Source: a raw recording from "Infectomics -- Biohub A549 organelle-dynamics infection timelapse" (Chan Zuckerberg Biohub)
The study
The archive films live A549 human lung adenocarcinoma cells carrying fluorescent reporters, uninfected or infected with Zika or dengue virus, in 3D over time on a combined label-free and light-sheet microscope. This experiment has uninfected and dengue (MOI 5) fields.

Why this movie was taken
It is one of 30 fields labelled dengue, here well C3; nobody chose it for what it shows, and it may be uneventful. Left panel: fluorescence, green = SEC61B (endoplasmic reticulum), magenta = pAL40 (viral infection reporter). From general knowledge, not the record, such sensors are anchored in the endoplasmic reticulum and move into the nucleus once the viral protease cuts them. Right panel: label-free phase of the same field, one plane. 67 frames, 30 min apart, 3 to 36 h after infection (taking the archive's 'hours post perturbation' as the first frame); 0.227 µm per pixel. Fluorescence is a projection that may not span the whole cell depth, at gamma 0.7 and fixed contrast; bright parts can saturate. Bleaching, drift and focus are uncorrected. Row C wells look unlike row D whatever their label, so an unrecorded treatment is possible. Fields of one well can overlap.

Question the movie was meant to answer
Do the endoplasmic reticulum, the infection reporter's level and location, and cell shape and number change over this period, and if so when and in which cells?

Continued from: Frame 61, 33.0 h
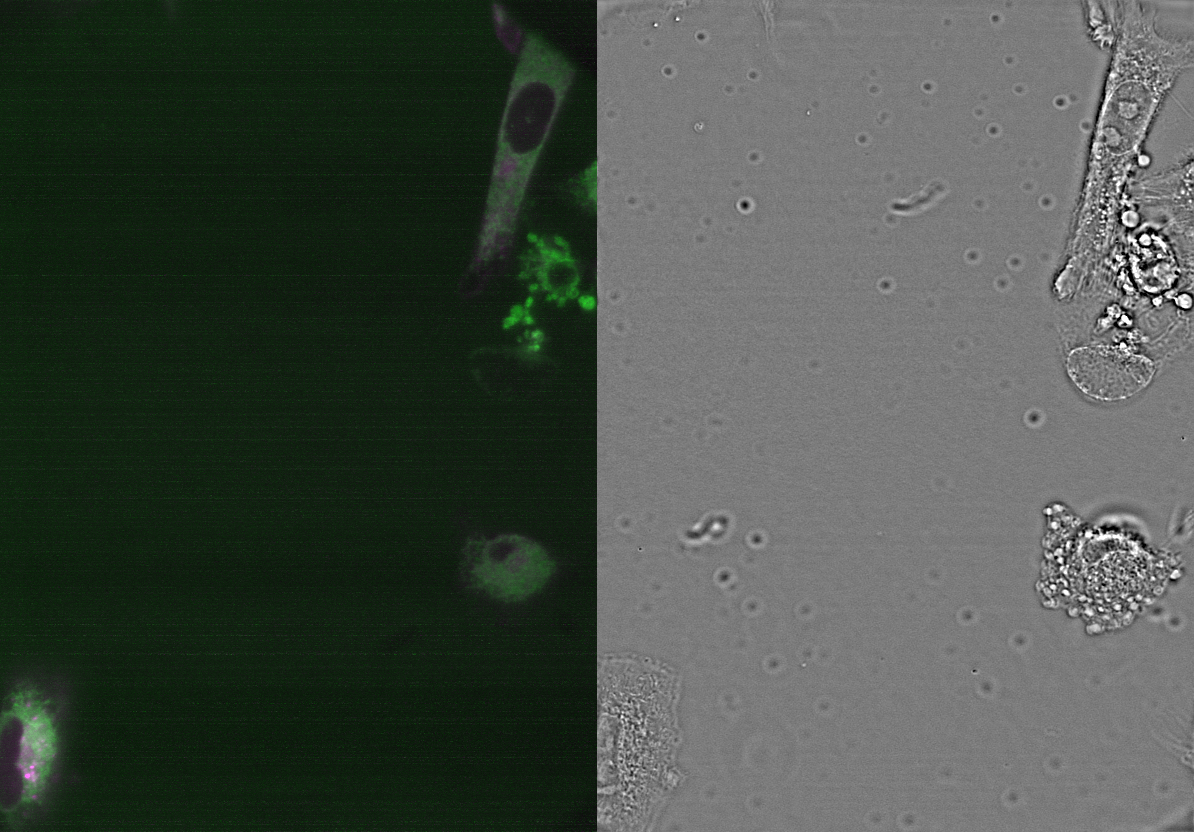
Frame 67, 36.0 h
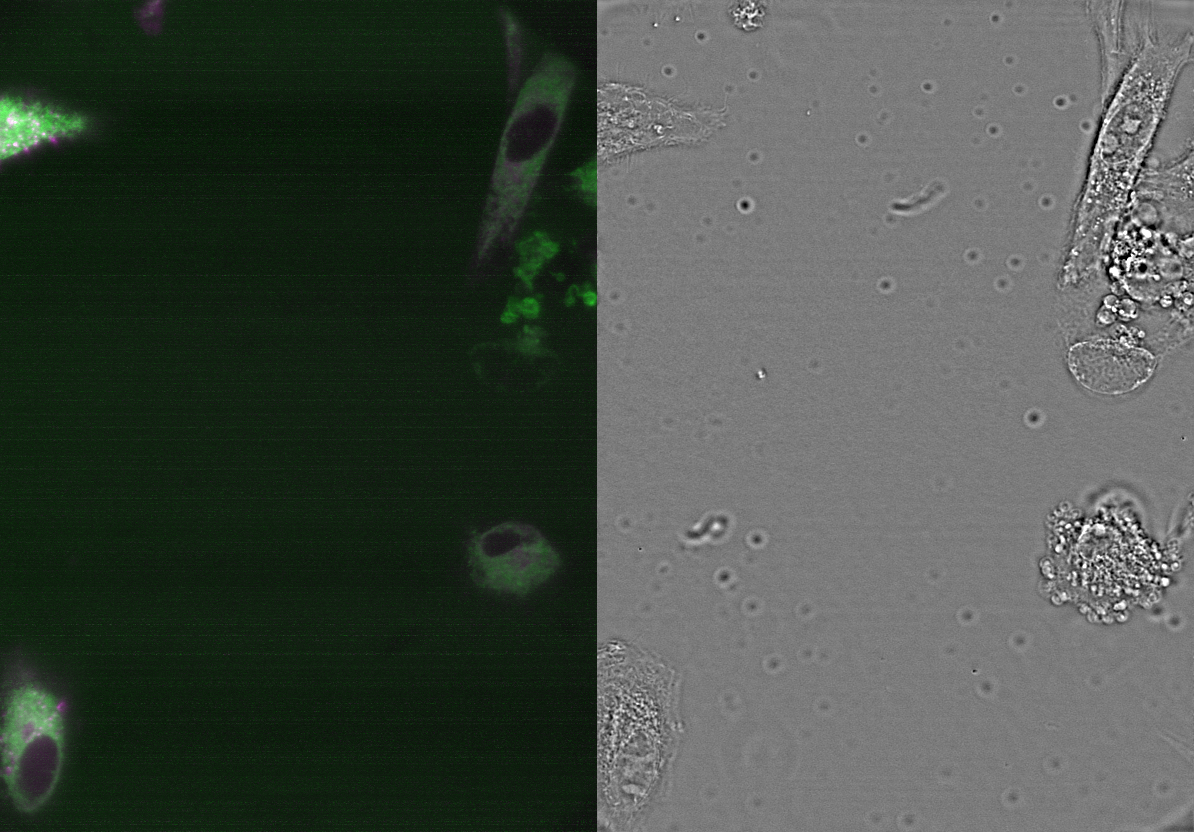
A new, strongly SEC61B-expressing cell is migrating into the empty area opposite the dead cell, behind a ruffled, reporter-edged knob that holds only a few strands of ER. The knob leads from 33.5 h, stalls at 34-35 h, then moves forward with ER-filled cytoplasm behind it. By 36 h the cell has a tapered tip with short fibres and no knob. It was probably a ruffling leading end that retracted or pinched off, although carried debris is possible; a similar body lies at the upper edge.

The reporter-rich cell below has brought its whole oval nucleus into view, with an even pAL40 haze and scattered puncta. The haze is no higher than at 31 h and only about a quarter of the cytoplasmic level, so there is no sign of viral protease release.

The dim upper cell draws its tip back by a few micrometres while its nucleus stays dark. In the small cell, ER veils the nucleus at 33.5-34 h and then clears, leaving it reporter-poor, which again favours focus or overlying ER. It still blebs. The dead cell's SEC61B bodies now look partly hollow, probably through vacuolation or swelling.

Through 36 h, migration, divisions and one death are clear, but dengue-driven ER remodelling or reporter activation is not.

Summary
A few A549 cells border an open area, moving by extending processes, pulling on adhesions and retracting. SEC61B shows how their ER follows: it fills cell bodies but lags behind leading tips. The bright cell rounded up at 9 h and re-formed two nuclear regions by 9.5 h. It then shared one ER mass around several nuclear profiles from about 12 h, probably after failed cytokinesis. The dim upper cell probably divided in the same half hour, but its daughters stayed joined by a midbody-like bridge until 11.5 h and then parted; the visible one repeatedly stretched and withdrew, leaving a thin tether at 21-22 h. The bright cell died between 24.5 and 25 h, probably by apoptosis, and left ER-filled bodies and, from 28.5 h, a nearly ER-empty blister that suggests secondary necrosis. The late-arriving reporter-rich cell rounded up at 28 h and respread, probably a third division. The small cell blebbed from about 4 h to 36 h, yet kept its footprint and a visible nucleus. Its SEC61B fell steadily about fourfold, and reporter also dims in an uninfected field, so bleaching probably explains much of the loss.

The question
Cell shape and number clearly change, through migration (8.5, 12.5, 22.5 h), mitosis (9-9.5 h, probably 28 h) and death (24.5-27 h). The bright cell's ER reorganises around mitosis and fragments at death, but no dengue-specific structure is resolved. The infection reporter never activates: in every tracked nucleus it stays below the surrounding cytoplasm and falls over time. The late reporter-rich cell is no exception, its nuclear haze dropping from 27.5 h to about a quarter of its cytoplasm. An uninfected field of well C2 looks the same. In contrast, in a dengue field of well D3, filmed with the same settings, nuclei already outshine the cytoplasm in several cells at 9 h and in most by 15 h, and a similar sensor in other cells responds from about 8 h [PMC9640912]. The observation time was therefore probably long enough. The cells in view may have escaped infection, or an unrecorded treatment of row C may have blocked it; another C-row dengue field (C4) also shows no clear activation. The movie cannot separate these, and few cells are in view.

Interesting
1. Probable failed cytokinesis preceded death by about 15 h. In A549 cells, failed cytokinesis activates caspase-2 through the PIDDosome, which stabilises p53 and causes p21-dependent arrest [PMC5287111]; whether that led to death here is a guess, and light stress is possible. I am moderately sure of the binucleation, unsure of the link. Membrane and DNA markers, a caspase reporter and counts in uninfected cells would test it.

2. Leading tips carry pAL40 but little SEC61B, as at 8.5 and 12.5 h and by about 7 µm at 31-33 h. Some reporter may be soluble, vesicular or at the plasma membrane. I am fairly sure of the pattern, but not of the compartment. Photobleaching recovery, organelle markers and a non-cleavable sensor would test it.

3. The small cell blebs for about 32 h without dying. Similar blebbing cells appear in an uninfected field of the same row, so dengue is not needed. Sustained cortical contractility or weak adhesion could cause it. ROCK or myosin inhibition, with viability and caspase dyes, would separate contractility from slow injury.

